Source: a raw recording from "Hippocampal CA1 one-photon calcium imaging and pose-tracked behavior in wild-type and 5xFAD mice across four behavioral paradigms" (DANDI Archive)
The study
The collection (201 sessions, 47 mice, three open-field designs and a contextual fear task, wild-type and 5xFAD mice, some given saline or MK-801) was made for asking how CA1 cells represent place, movement, objects and context across days, genotypes and treatments.

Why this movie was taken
It is one routine recording of many, not chosen for its content. Wild-type female mouse H27, 8 months, freely explores a 44 x 44 cm arena with four fixed objects, day 4 of 4. Dorsal CA1 is imaged through a GRIN lens; virally expressed GCaMP6s brightens as calcium rises in active neurons. Left: fluorescence, fixed contrast. Right: local dF/F above each pixel's 30th percentile, 0 (black) to +22.6% (white), diffuse background removed, so field-wide changes show only on the left. Clip 0-59.43 s, from 270 s into the session; 178 frames, about 0.34 s apart, each averaging 10 raw frames, so fast changes are blurred. 2.53 µm per pixel; rigid motion correction; lossy compression leaves blocky texture. The animal is not shown. Scored: rearing 17.0-18.9 s; object 4 23.6-24.3 s; object 2 37.3-38.4 s; centre 21.8-25.1, 32.8-33.5, 36.6-42.8 s; otherwise mostly by walls or in corners. Two-second mean speed 1-12 cm/s, highest from 32-34 s.

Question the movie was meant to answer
Which places in the CA1 field change in calcium signal, when, and does this relate to the mouse's position, speed, rearing or object visits?

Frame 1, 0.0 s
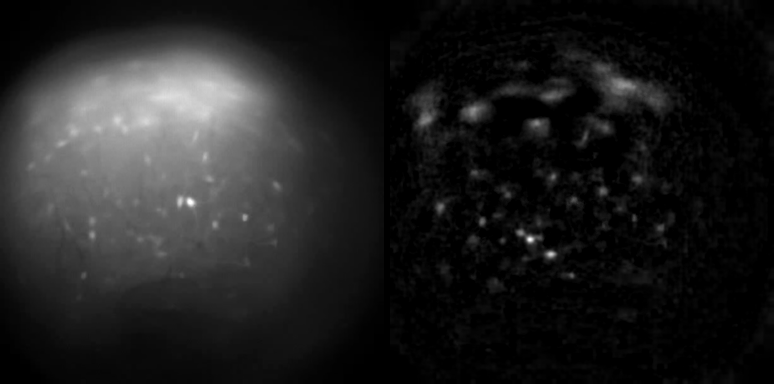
Dorsal CA1 is seen here from above through a GRIN lens. Its pyramidal neurons, packed in a thin sheet, receive input from CA3 and entorhinal cortex. In other work, many fire bursts only in particular places, and neighbours in the sheet often have unrelated place fields. Each burst opens voltage-gated calcium channels, and GCaMP6s turns the calcium entry into a brightening that rises over a fraction of a second and fades over one or more, so the signal is a smoothed report of spiking. The recording asks whether those transients follow this mouse's position, speed, rearing or object visits in an arena where it is on its fourth day.

At this moment activity is sparse. Two compact, probably somatic sources in the lower-middle field stand well above their own baseline, with a weaker neighbour beside one and fainter ones scattered around. The brightest pair in raw fluorescence, near the centre, is barely elevated in dF/F, so strong indicator expression or persistently high calcium probably explains it better than a current burst. Broad, soft patches along the upper field are also raised; these are probably pooled out-of-focus cells and neuropil, not single neurons. Dark branching lines are probably blood vessels. One frame cannot link any cell to behaviour.

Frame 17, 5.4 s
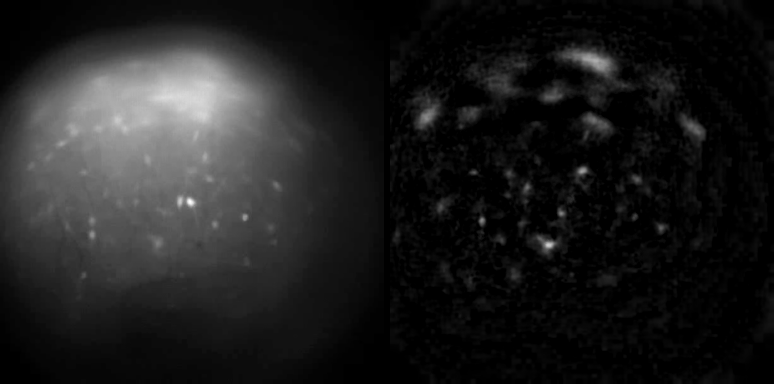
CA1 activity passes from one small set of cells to another. The two lower-middle sources that led at the start fade within about two seconds with no sign of renewed firing, a fall that fits calcium clearance and slow GCaMP6s decay after a burst. A compact cell just below the centre then flares at 4.4 s and is weak a second later, when another source lights between the sites of the first two, probably a different neuron, and a smaller one brightens higher up. The bright central pair stays nearly constant, supporting high resting fluorescence over bursting.

The upper patches change more slowly and out of step: one strengthens by 2.7 s and lasts seconds, another appears at the right margin, and the topmost builds through 5.4 s as the initial upper-right patch fades. Pooled out-of-focus activity probably explains them, though focus shifts could contribute. No rearing or object visit was scored here, so neither explains the turnover; movement through place fields might, but single transients cannot show it.

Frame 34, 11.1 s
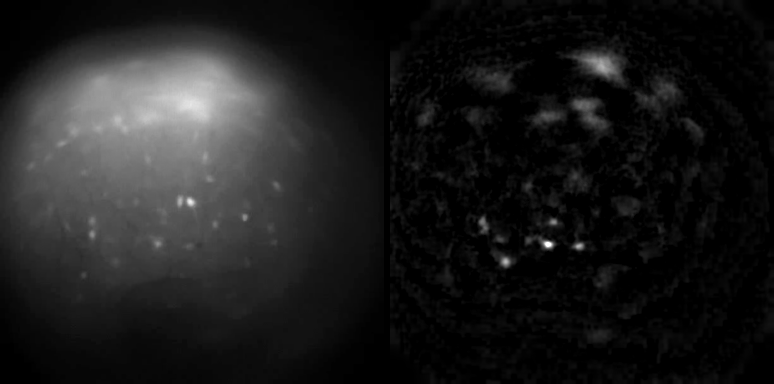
One lower-middle neuron, already rising at 5.4 s, now drives the strongest event so far. Its raw fluorescence climbs for about two seconds to a peak near 7.4 s, then falls steadily to about 60% of that peak by 11.1 s. The gradual rise suggests several bursts, and a fall slower than that of the first-seen cells suggests that firing tapers off rather than stops at once. The dF/F display is at its ceiling and hides this early decline. A second source, about 80 µm away, is barely visible at 7.4 s, strong from 8.1 to 9.1 s and fading by 10.1 s. This staggered onset and earlier decline argue for two neurons with overlapping activity, not one spreading signal. One of the two cells lit at 0 s, beside the main source, brightens again briefly near 9.7 s. Farther left, one cell flares at 6.4 s and fades while a neighbour strengthens toward 11.1 s.

The topmost patch stays raised as the broad upper-left patch weakens and nearer-centre ones change shape, probably out-of-focus activity or tissue shift. No rearing or object visit is scored and the mouse is nearly still, at about 1 cm/s. Lingering within place fields could sustain such firing, but that remains a guess; in other work CA1 also bursts during immobility.

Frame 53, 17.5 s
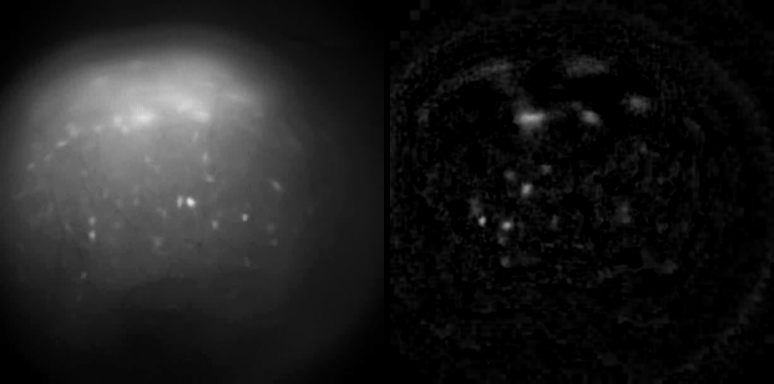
CA1 activity moves to new cells just as rearing begins. The lower-middle neuron that dominated earlier declines smoothly throughout, its raw signal falling from about half its peak near 11.5 s to about a quarter by 15 s and almost nothing by 17.5 s. No step or rebound interrupts the fall, so calcium clearance outpaces any remaining firing. A separate cell to its left stays elevated from 11.1 to 17.5 s, which argues against a general shutdown.

In the upper field, one compact source rises within about a second at 13.1 s, then fades over several seconds. This fast-rise, slow-decay course resembles a burst from one blurred neuron or a few, so not all upper patches are slow pooled activity.

By 17.5 s, half a second into the rear, another upper source and a cell left of centre have brightened. The cell was already faintly raised at 16.5 s, before rearing was scored, and its site was also active near 6 s with no rear. Place input, preparation to rear or coincidence could explain it; for the blurred upper source, head-movement focus shift is also possible. One rear cannot separate these.

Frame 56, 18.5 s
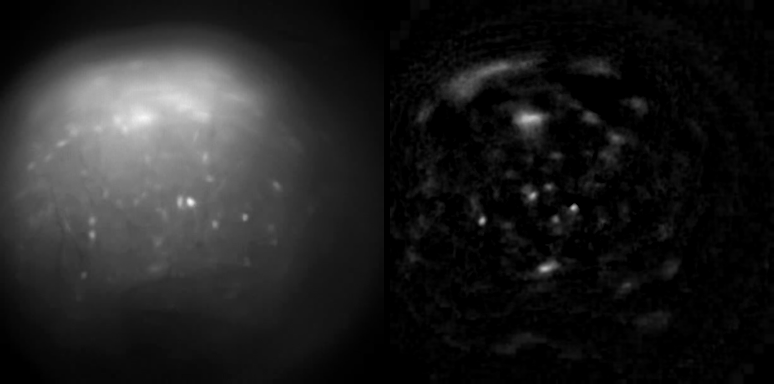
As the rear continues, the whole CA1 field brightens while single cells keep taking separate turns. Raw fluorescence rises by about 8 to 9% between 17.5 and 18.5 s. A rise this broad fits pooled calcium in out-of-focus cells and neuropil, although blood-volume or light-path changes as the head lifts could do the same, and nothing here separates them.

Left of centre, the cell lit at 17.5 s dims while a touching neighbour brightens by 17.8 s and stays up. A bright cell farther left holds its place, so this is probably a second neuron rather than movement. The cell to that one's right fades, and another just below the centre flares at 17.8 s and weakens by 18.5 s.

At 18.1 s, several local changes arrive together: an elongated lower source, the broad upper-left crescent and soft lower-right patches. Residual sideways movement of the tissue is under a micrometre and, across the field, vessel contrast changes little, so a large shift is unlikely, but a small tilt could still reshape the blurred patches. The elongated source could be a real blurred burst. Synchrony with one rear remains weak evidence of rear-related coding.

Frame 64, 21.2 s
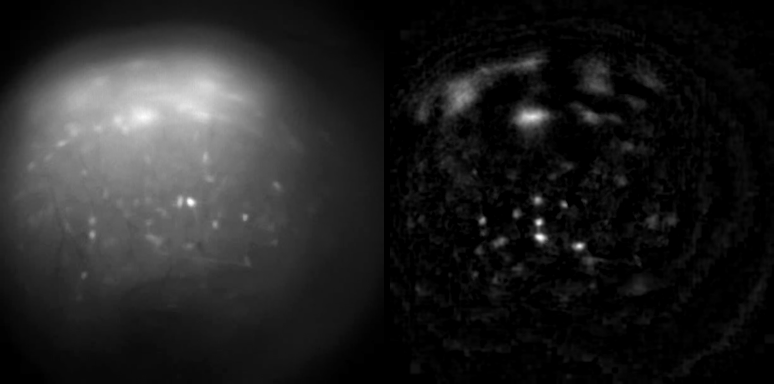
CA1 recruits a group of cells after the rear ends, with staggered onsets, and several are firing again rather than for the first time. A lower-left cell is already strong at 18.8 s, peaks near 19.1 s and is faint by 21.2 s, consistent with a brief burst followed by calcium clearance and indicator decay; its site matches the cell that flared near 6.5 s. A cell below centre is intense by 19.5 s. Its lower neighbour appears at 19.8 s and becomes the stronger of the two by 21.2 s, while another source above them rises at 20.1 s. One to their lower right builds more gradually, at the site of the second source seen at 8 to 9 s. These separate time courses argue for distinct neurons rather than a shared focus change. Movement through overlapping place fields could recruit them in turn, but they were active before the scored centre entry at 21.8 s and no object visit was scored.

The field-wide brightening does not reverse when the rear ends: raw fluorescence stays roughly 12% above its pre-rear level as the mouse begins to move faster, so it is not specific to rearing. The elongated lower source fades by 19.5 s, so its link to rearing remains ambiguous. The compact upper source outlasts the rear, making a purely transient rearing artefact less likely.

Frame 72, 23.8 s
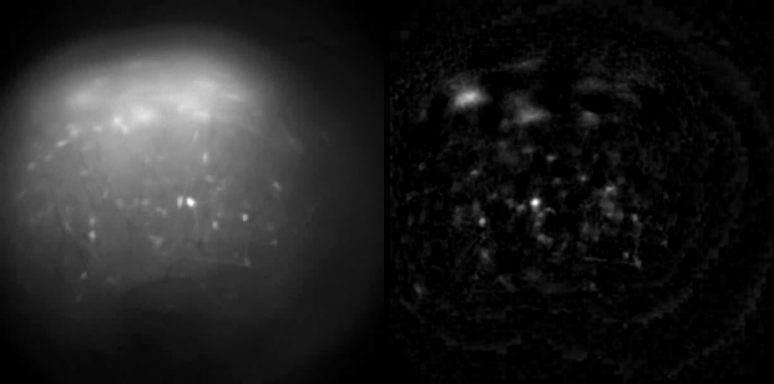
CA1 activity hands over within the column of cells below centre as the mouse enters the arena centre. The two lower neurons dim from about 22.2 s and are faint by 23.8 s, as does the lower-right cell, consistent with bursts ending and calcium clearing. The source above them, modest at 21.2 s, strengthens between 22.2 and 22.8 s and stays bright, so it probably fired again rather than simply decaying. A cell to the left stays elevated, arguing against general silencing.

The top cell's strengthening follows centre entry at 21.8 s and precedes the object 4 visit at 23.6 s. A place-related input is plausible, but its earlier activity and this single pass leave that unproven; the visit's first moments bring no clear new burst.

Above, the broad left crescent gives way to a compact source by 22.8 s while its central neighbour slowly fades, probably different blurred neurons. Faint clusters and thin lines emerging to the right suggest a focus or tissue shift too, so I would not count them all as firing.

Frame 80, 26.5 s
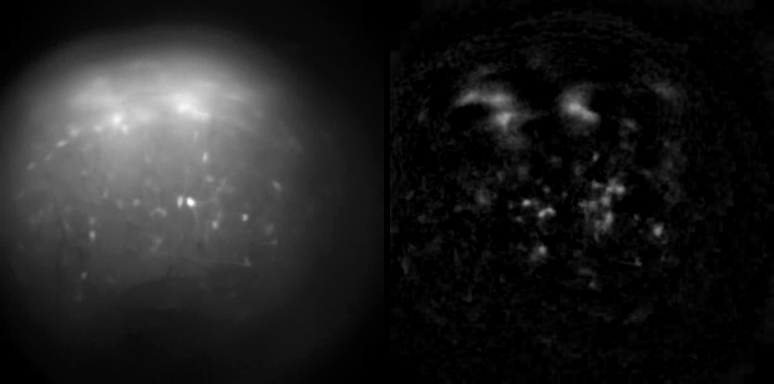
CA1 activity passes between neighbouring neurons as the mouse leaves object 4 and then the centre. The top cell of the column below centre stays bright through 24.2 s, while the visit lasts, then dims by 24.8 s. A separate cell to its lower right, about 50 µm away, brightens by then and leads at 25.2 s, still inside the scored centre period. Fading of one source beside the other's rise suggests a burst decaying as another neuron fires, possibly under changing place input, but one visit cannot distinguish object, place and chance.

After the mouse leaves the centre at 25.1 s, a lower-right source emerges and a cluster to the right of the column strengthens by 26.2 s. In the upper field, one source builds from 24.8 s, while the left compact source stretches into an arc and a second patch appears below it. Blurred cells may be firing, but the arcs bordering dark areas and the fading fine lines suggest that a tissue or focus shift contributes too.

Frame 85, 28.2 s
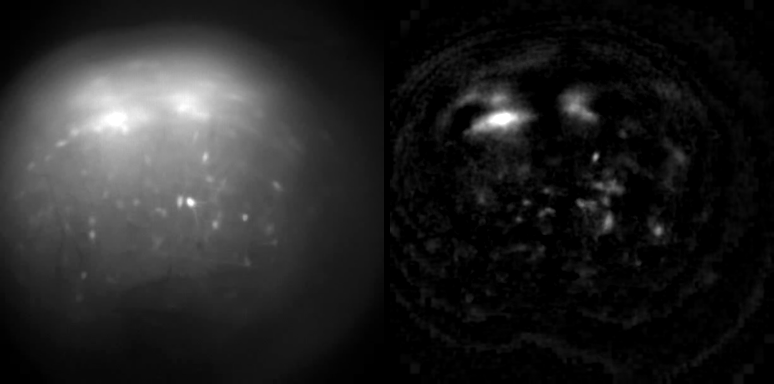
A blurred group of cells, or one strongly active out-of-focus neuron, at the upper left now dominates CA1 activity. The patch below the left arc builds from 26.9 s to a near-ceiling peak by 28.2 s and brightens in raw fluorescence too. A rise lasting over a second suggests repeated firing or staggered recruitment rather than one brief burst. The central upper patch dims slightly meanwhile, so a uniform brightness change cannot explain it. Raw fluorescence also rises across the field by several per cent, which accounts for the faint rings near the lens edge: they follow grey-level steps in the dim margin and do not report a focus shift. Local calcium entry therefore probably contributes most at the upper left.

Lower down, the cells left of the column below centre dim, as does the column's lower-right member, fitting calcium clearance. A small cell above the right-hand cluster brightens gradually, while that cluster stays patchily active. The lower-right source dips near 27 s and recovers by 27.9 s, perhaps by renewed firing.

No rear, object visit or centre entry is scored; place input near a wall or corner remains possible but untested.

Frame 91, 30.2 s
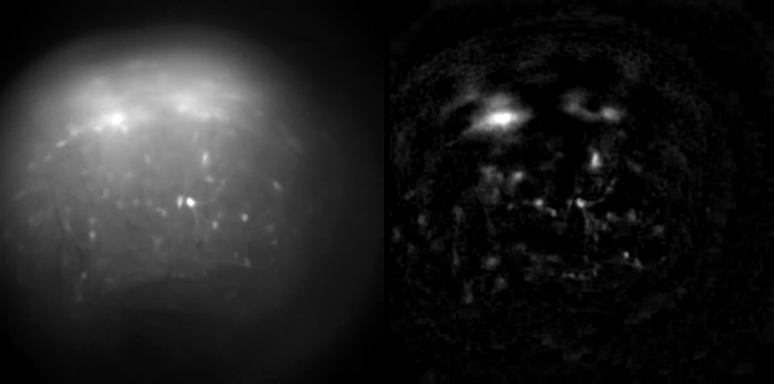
Several new CA1 sources brighten by 30.2 s as the cells to the right of centre quieten, while a focus shift probably alters the view too. The upper-left group stays near ceiling until 29.9 s and then eases slightly, so sustained firing fits better than one decaying burst. The right-hand cluster and lower-right source fade from about 29.2 s, consistent with calcium clearance, and a lower cell is up only briefly around 28.9 s. At 30.2 s the small cell above the cluster strengthens abruptly, along with a source left of centre and a spot beside the upper central patch.

The steady bright neuron near the centre now shows branching processes, probably dendrites, clearest at 29.5 to 29.9 s. Its soma rises in dF/F too, so it may be firing, but fine lines sharpen elsewhere, favouring at least some focus change. Processes lying in the imaging plane could suggest an interneuron, though that is a guess. No scored behaviour accompanies this turnover.

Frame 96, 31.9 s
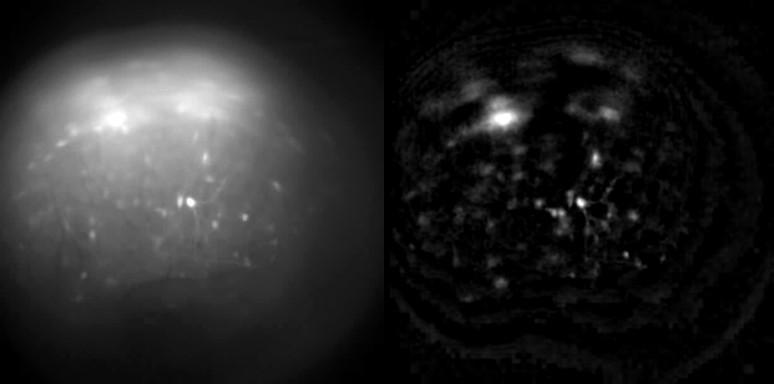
CA1 recruits a small group of cells around the bright central pair, while the upper-left source stays near ceiling for over three seconds. It rebounds near 31.2 s after its slight easing at 30.2 s, so continued firing or overlapping bursts fit best. The source left of centre fades to a faint trace by 31.9 s, consistent with calcium clearance, while the small cell above the pair eases only slightly.

The left member of the pair brightens at 31.2 s and weakens by 31.9 s, as the right soma and its probable dendrites strengthen. A cluster to their lower left appears at 31.6 s and grows. Staggered timing suggests separate neurons firing, but tissue shift could also alter this adjacent pair.

Raw fluorescence rises by about 13% across the field between 30.9 and 31.9 s, while vessels lose a little relative contrast. That is what extra diffuse light would do, so pooled calcium in out-of-focus cells and neuropil is a better candidate than sharper focus, though changes in blood volume or illumination are not excluded. The mouse's fastest period is scored from 32 s, so this may accompany movement onset; centre entry has not yet occurred.

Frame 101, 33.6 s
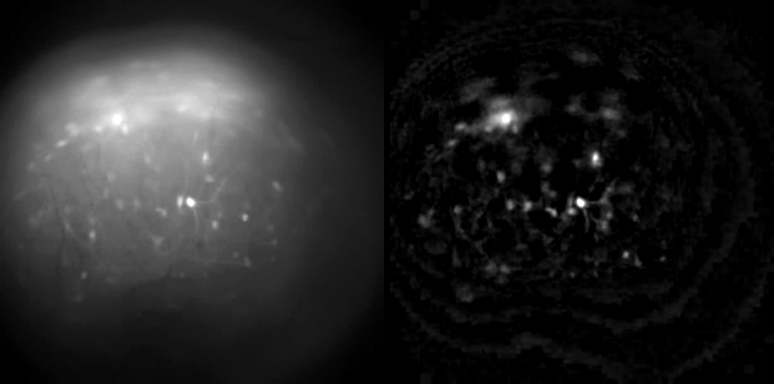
CA1 keeps a few neurons active and adds new ones as the mouse, in its fastest period, briefly crosses the centre (32.8 to 33.5 s). The small cell above the central pair strengthens from 32.2 s and stays bright, so renewed firing fits better than decay. The right member of the pair also stays strong beyond the crossing. Its nearby processes persist while the long lower one fades, which could reflect a change of focal plane as much as dendritic calcium.

A cell up and left of the pair, faint by 32.6 s, is clear by 33.2 s, and two farther left in the pair's row strengthen by 33.6 s. Place or speed input could recruit them, but the first brightened before centre entry, and one pass cannot separate the two.

The field-wide glow peaks near 32.2 s, as fast movement begins, and falls by about 7% by 33.6 s. The upper-left source eases and tightens into a compact core with small neighbours as calcium there probably falls. Vessels look clearer mainly because the haze thins, so most of this needs no focus shift, though a small one could help reveal the fine processes and the new cells.

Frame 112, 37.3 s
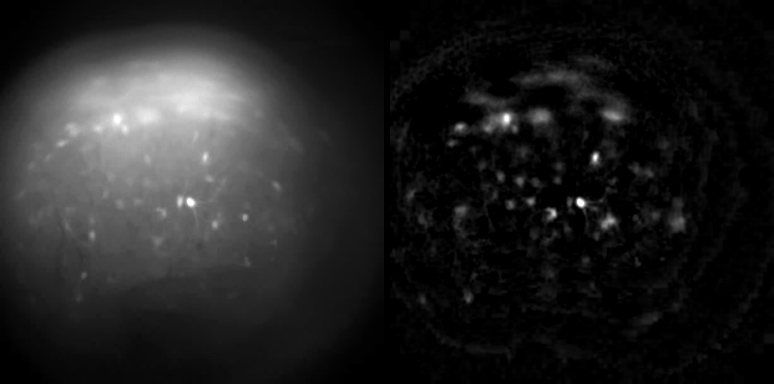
CA1 keeps a stable trio of sources active through these four seconds while cells around them take brief turns. The compact upper-left core, the small cell above the central pair and the pair's right soma all stay bright. This outlasts the decay seen after single bursts, so repeated firing is likely, though altered focus could sustain some of it. The soma's upper-right process fades while the soma holds.

After the fast run, a cell below and left of the pair appears at 34.2 s and is nearly gone by 36.6 s. Two others, below and to the right of the pair, rise by 35.6 s and weaken by 36.6 s, consistent with short bursts and calcium clearance. A blurred patch beside the upper-left core rises by 34.9 s and persists.

Between centre entry (36.6 s) and the start of the object 2 visit (37.3 s), a source to the pair's lower right brightens, with patches at the upper right and right margin. Place or object input is possible, but the broad upper arcs also change shape, suggesting some tissue shift.

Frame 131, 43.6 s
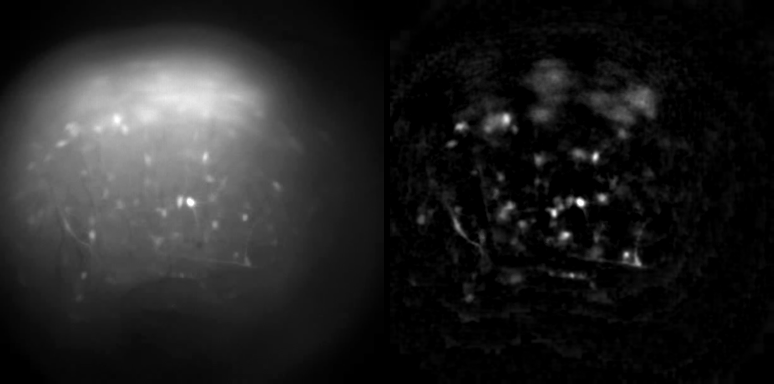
CA1 activity passes through several groups as the mouse visits object 2 and crosses the centre. The blurred upper central source, already up at 37.3 s, nears ceiling by 38.3 s, also brightens in raw fluorescence, and then fades over about four seconds. That local course fits strong firing followed by slow calcium decay in out-of-focus cells. The source to the central pair's lower right dims by 39.3 s, just after the visit ends. Both were active beforehand, so object coding remains unproven.

While the mouse stays in the centre, one cell up and left of the pair flares at 39.3 s and a nearer one takes over at 40.3 to 41.6 s. Cells beside the pair's left member peak near 42.6 s. Overlapping place fields could recruit them in turn.

Thin branching processes emerge at lower right by 42.6 s, before centre exit, and at far left by 43.6 s. They are probably dendrites, perhaps filled with calcium, but their sharpening at widely separated sites favours a focus shift.

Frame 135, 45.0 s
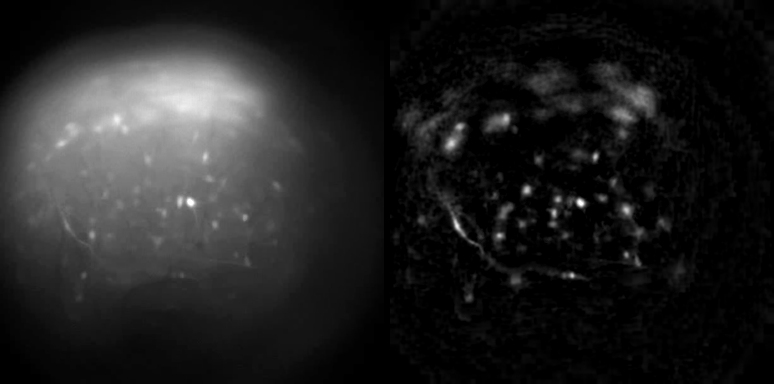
CA1 activity changes hands again after the mouse has left the centre, with cells rising and falling at different times. The source to the central pair's lower left fades steadily and is faint by 45.0 s, consistent with calcium clearance. One cell farther left and another to the pair's right build from about 44.3 s, and a cell up and left of the pair appears abruptly at 45.0 s. That last site is the one that lit at the start of the rear, so its firing does not depend on rearing. These separate onsets suggest distinct neurons firing. The pair's right soma stays bright. The small cell above it dims by only about a tenth and remains far above its early level, so its long activity continues.

At the upper-left edge, the lower of two small sources swells and overtakes its neighbour from 44.3 s, probably firing in a blurred cell.

The far-left process stays bright and now appears to run into a line curving below the cells, while the lower-right process weakens. Vessel contrast has also risen by about a tenth since 42 s, so a tilt or focus shift fits better than calcium spreading along one neuron, though separate dendritic signals remain possible. No rear, object visit or centre entry accompanies the turnover.

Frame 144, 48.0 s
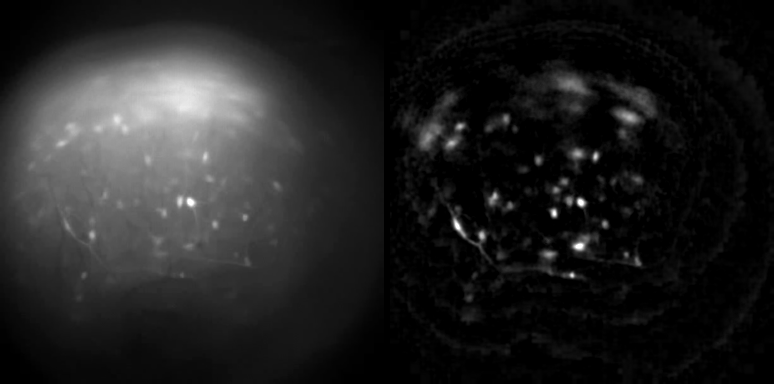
CA1 activity passes through three successive groups while the mouse moves slowly, mostly in a corner, and no rear, object visit or centre entry is scored. The cell up and left of the central pair that was rising at 45.0 s is joined by a nearer neighbour at 45.3 s. Both are intense through 46.0 s, then fade over about two seconds, fitting short bursts followed by calcium clearance. A cell farther left peaks around 46.3 to 47.0 s, while one to the pair's lower left strengthens. Two lower sources, absent at 47.0 s, brighten together at 47.3 s and show in raw fluorescence, so near-coincident bursts are likely. Both sites have fired before: the right-hand one at 8 to 9 and 21 s, the left-hand one at 0 s. Position within the arena may recruit these groups in turn, but that is a guess.

The blurred patch above the pair builds more slowly, probably through sustained or staggered firing.

The lower-right process reappears by 46.3 s, and the far-left one stays sharp beside a newly clear small source. Vessels are now at their clearest so far, so a focus shift probably explains much of this, and of the greater number of distinct sources, though calcium in the small source cannot be excluded.

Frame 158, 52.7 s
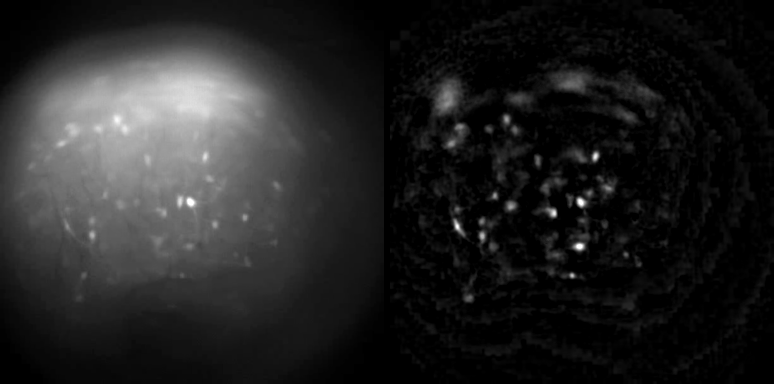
One lower neuron, or a tight cluster around it, drives this interval's strongest CA1 activity. The right-hand of the two sources that appeared at 47.3 s rises in two steps: its raw signal sags by 48.3 s, then doubles to a plateau from 49.7 to 50.7 s before falling to about half by 52.7 s. The second step is renewed calcium entry, so at least two bouts of firing are likely, followed by clearance. Its left companion dims at 49.7 s, rebounds at 50.4 s and fades, so the two probably fire independently despite their shared onset. The event's rise and plateau fall within a corner stay (46.2 to 51.4 s), which is suggestive of place input, but this cell also fired by the wall earlier. A cell well left of the central pair brightens by 52.0 s.

At the upper left, the lower arc fades as a higher patch builds through 52.0 s. Nearby small cells hold their places, favouring turnover among blurred cells over simple displacement.

The far-left process loses its long extension, the lower-right one largely disappears and vessel contrast drops, which fits partial reversal of the earlier focus shift. As the mouse starts a second fast run (about 11 cm/s from 52 s), raw fluorescence rises across the field by about 12%. The rise again suggests a movement-linked diffuse signal; the clusters appearing near the pair then are less certain as single cells.

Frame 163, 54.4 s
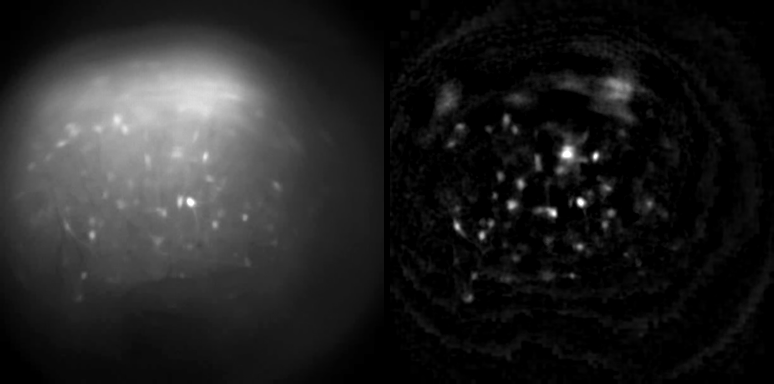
A CA1 neuron above the central pair starts a sharp calcium transient as the lower neuron's long event ends. At the new site, only a faint smear is present through 53.7 s; a diffuse glow appears at 54.1 s and becomes an intense core by 54.4 s, also visible in raw fluorescence. That speed and local rise fit a burst. Its short arms could be calcium-filled proximal dendrites, though scattered light or neighbouring neuropil could produce a similar halo. The adjacent small cell stays bright and in place, which argues against simple displacement.

The lower neuron keeps fading, consistent with calcium clearance without strong renewed firing. A cell up and left of the pair rises from 53.1 s, peaks near 53.7 s and weakens by 54.4 s, so it probably fired a shorter burst.

At the upper right, a broad patch builds from 53.4 s as its central neighbour dims, suggesting turnover among blurred cells, although tissue shift could contribute. No rear, object visit or centre entry is scored, but these changes come during a fast run by the wall (about 11 cm/s, 52 to 54 s), and the new neuron's onset at 54.1 s falls as the mouse reaches a corner at 54.2 s. Place or movement input is therefore plausible, on one occurrence.

